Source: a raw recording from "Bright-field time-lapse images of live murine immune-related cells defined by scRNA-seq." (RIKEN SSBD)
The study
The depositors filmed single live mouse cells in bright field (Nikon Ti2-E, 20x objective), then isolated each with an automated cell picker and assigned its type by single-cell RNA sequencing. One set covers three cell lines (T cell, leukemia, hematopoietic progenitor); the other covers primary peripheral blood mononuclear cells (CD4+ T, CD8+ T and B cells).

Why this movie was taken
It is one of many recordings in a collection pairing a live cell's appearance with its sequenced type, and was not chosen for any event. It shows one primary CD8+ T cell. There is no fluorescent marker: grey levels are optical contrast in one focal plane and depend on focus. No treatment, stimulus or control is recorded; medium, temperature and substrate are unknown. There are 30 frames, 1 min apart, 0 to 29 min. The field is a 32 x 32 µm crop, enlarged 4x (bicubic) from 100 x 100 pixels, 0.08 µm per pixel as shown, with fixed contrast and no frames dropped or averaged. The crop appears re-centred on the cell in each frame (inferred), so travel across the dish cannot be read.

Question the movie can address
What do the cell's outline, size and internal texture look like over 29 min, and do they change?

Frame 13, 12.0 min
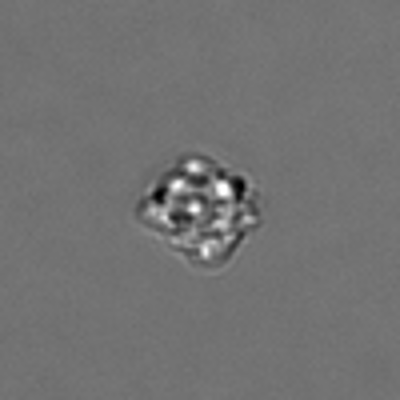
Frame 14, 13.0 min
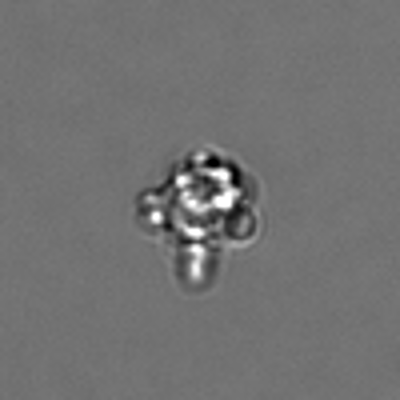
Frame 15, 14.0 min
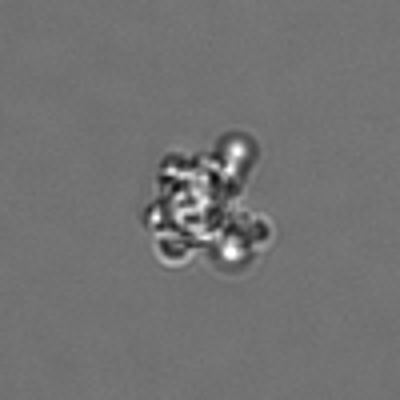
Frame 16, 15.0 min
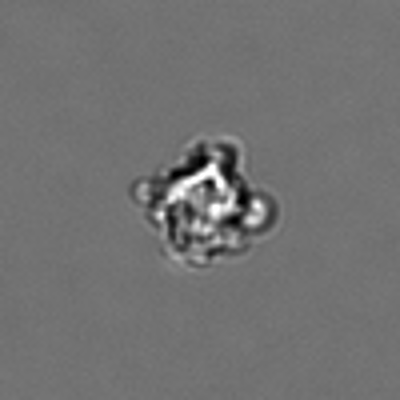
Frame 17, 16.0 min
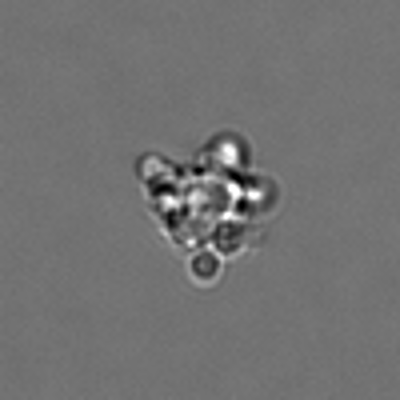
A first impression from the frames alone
The cell divides into joined lobes, then regathers into one smooth sphere without visibly losing a piece. From 12 to 23 min the T cell looks as if it is fragmenting, with up to six joined lobes spanning nearly 14 µm. From 24 to 29 min it closes into one round body about 7.4 µm across, and nothing is seen to come free. Apoptotic blebbing is known often to end in apoptotic bodies or a shrunken corpse, while stressed cells can recover from blebbing. This cell fits neither outcome cleanly, because it re-forms as one body but does not resume its earlier surface activity. A fully reversed fragmentation-like episode in a primary T cell would matter, because one frame at 19 or 21 min would probably be scored as dying.

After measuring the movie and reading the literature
Blebbing T cell regathers, smaller; fate unknown
One mouse killer T cell bubbled into several joined lobes for about twelve minutes and then drew back into one rounder, smaller body without a detectable piece coming free in view, but the film cannot tell whether it was dying or recovering.

The test that would settle this cell's fate cannot be run: there is no death marker, no later frame and no sequencing profile here. What follows is one cell and one event.

For its first 11 minutes this CD8+ T cell is a rough-surfaced, roughly round body of steady size (69-72 um2). At 12 to 13 minutes it throws out round blebs, and between 17 and 23 minutes it is mostly a cluster of joined lobes spanning up to about 15 um. From 23 minutes the lobes are drawn in, and by 27 minutes there is one rounded body. It is a single connected object in all 30 frames. I tested whether a lost piece would be seen: a real lobe pasted into the background was found in 30 of 30 trials, and in 29-30 of 30 when shrunk to about 0.8 um at half contrast or more; the untouched movie gives none. Pieces that left the crop, hid against the cell or were very faint would be missed.

The first reader's description therefore holds, but 'fully reversed' does not. The final area is 20% smaller at every threshold. Flattening at the start or focus could contribute, and volume is not measured. Lobe outlines are still visible inside the body at 25 to 27 minutes, so complete fusion is likely rather than shown. The interior texture is steadier than before, but a quiet round CD4+ cell is equally steady, and the outline moves as it did at the start. Those results count against reading the end state as dead.

The movie therefore leaves two main possibilities. Death with blebs retracted, about even odds, fits the shrinkage; apoptotic blebs are known to retract slowly (PMC6414319), and in Jurkat T cells blebbing and break-up are separate steps (PMC6288192). Stress blebbing with recovery, about one in three, is known in neuronal lines (PMC10329692), and living primary T cells can bleb (PMC7028084). The claim that the cell fits neither outcome is too strong: it is compatible with both.

Could processing have made this? Enlargement and re-centring cannot create separate lobes; focus alters their brightness, and contrast clips in many frames. Sampling once a minute hides how individual blebs form and merge, and a single plane hides overlap.

Among five other movies none shows the full sequence; one CD4+ cell becomes lobed and is unresolved at the end, four do not. The record says nothing of this, and no paper was found. What remains is a modest new example of known behaviour, and a warning that one lobed frame does not show that a cell has come apart.

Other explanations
(1) Reversible stress blebbing with recovery, about 33%. For: one body, blebs absorbed, end state like a quiet round cell by the measures above, recovery from blebbing published in other cells (PMC10329692). Against: smaller area, original texture not regained, no crawling afterwards, only about 3-5 min seen after regathering. (2) Collapse of blebs through a leaky membrane, about 10%. For: contrast SD falls 41 to 26 between frames 23 and 24. Against: a focus shift explains that too; the cell shrinks rather than swells. (3) Shedding outside the view or depth accounts for the smaller size, about 5% as the main explanation; excluded only inside the crop and near focus. (4) Cell swap by the tracker, or pure focus or processing artefact, under 3% together: single object, no neighbour, continuous regathering in frames 23-30. Separate caution: frames 26-28 still show lobe outlines inside the body, so full three-dimensional fusion by 29 min is likely but not shown.

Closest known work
Nearest: PMC6414319 (passages opened): human embryonic stem cells; same: healthy and apoptotic blebs both form and retract, apoptotic ones slowly; differs: cell type, caspase and mitochondrial reporters used, single blebs scored rather than whole-cell lobing. PMC10329692 (passages opened): neuronal lines regain normal form after profound blebbing once ethanol is removed; differs: cell type, time scale of hours, known stressor, recovery demonstrated. PMC6288192 (passages opened): Jurkat T cells bleb over 4 h after UV, with break-up into apoptotic bodies described as a later, separately regulated step; differs: human line, induced death. PMC7028084 (passages opened): Arp3 knock-down makes primary T cells bleb without extra annexin V binding; differs: knock-down, no whole-cell lobing sequence in the passages read. PMC4876976 (passages opened): cancer stem cells rebuild apoptotic bodies into 'blebbishields'; differs: cancer cells, later growth. PMC8087448 (passages opened): caspase-cut ROCK1 drives apoptotic contraction and blebbing in fibroblasts. PMC5655817 (not opened, abstract only): anastasis overview. Left as new: only one unlabelled primary CD8+ T-cell example with whole-cell lobing regathered in about 6 min.

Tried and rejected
My own earlier argument that steadier texture points to death is withdrawn: a quiet round CD4+ cell and the round phase of a crawling CD8+ cell are as steady. Duplicate frames: all consecutive pairs differ (2.3-7.7 grey levels), background constant. Cell swap: no second object. Gain-5 view clipped to white, uninformative. First background spot search (z scores) was noisy across movies and is replaced by the pasted-lobe test. Contour-change values at intervals 11-12, 12-13 and 23-26 are affected by leaky masks and not used. Lobe volume sum (about 168 and 151 um3, read by eye, against 230-268 um3 for the final sphere by mask diameter) does not match and is too rough to show conservation or loss.

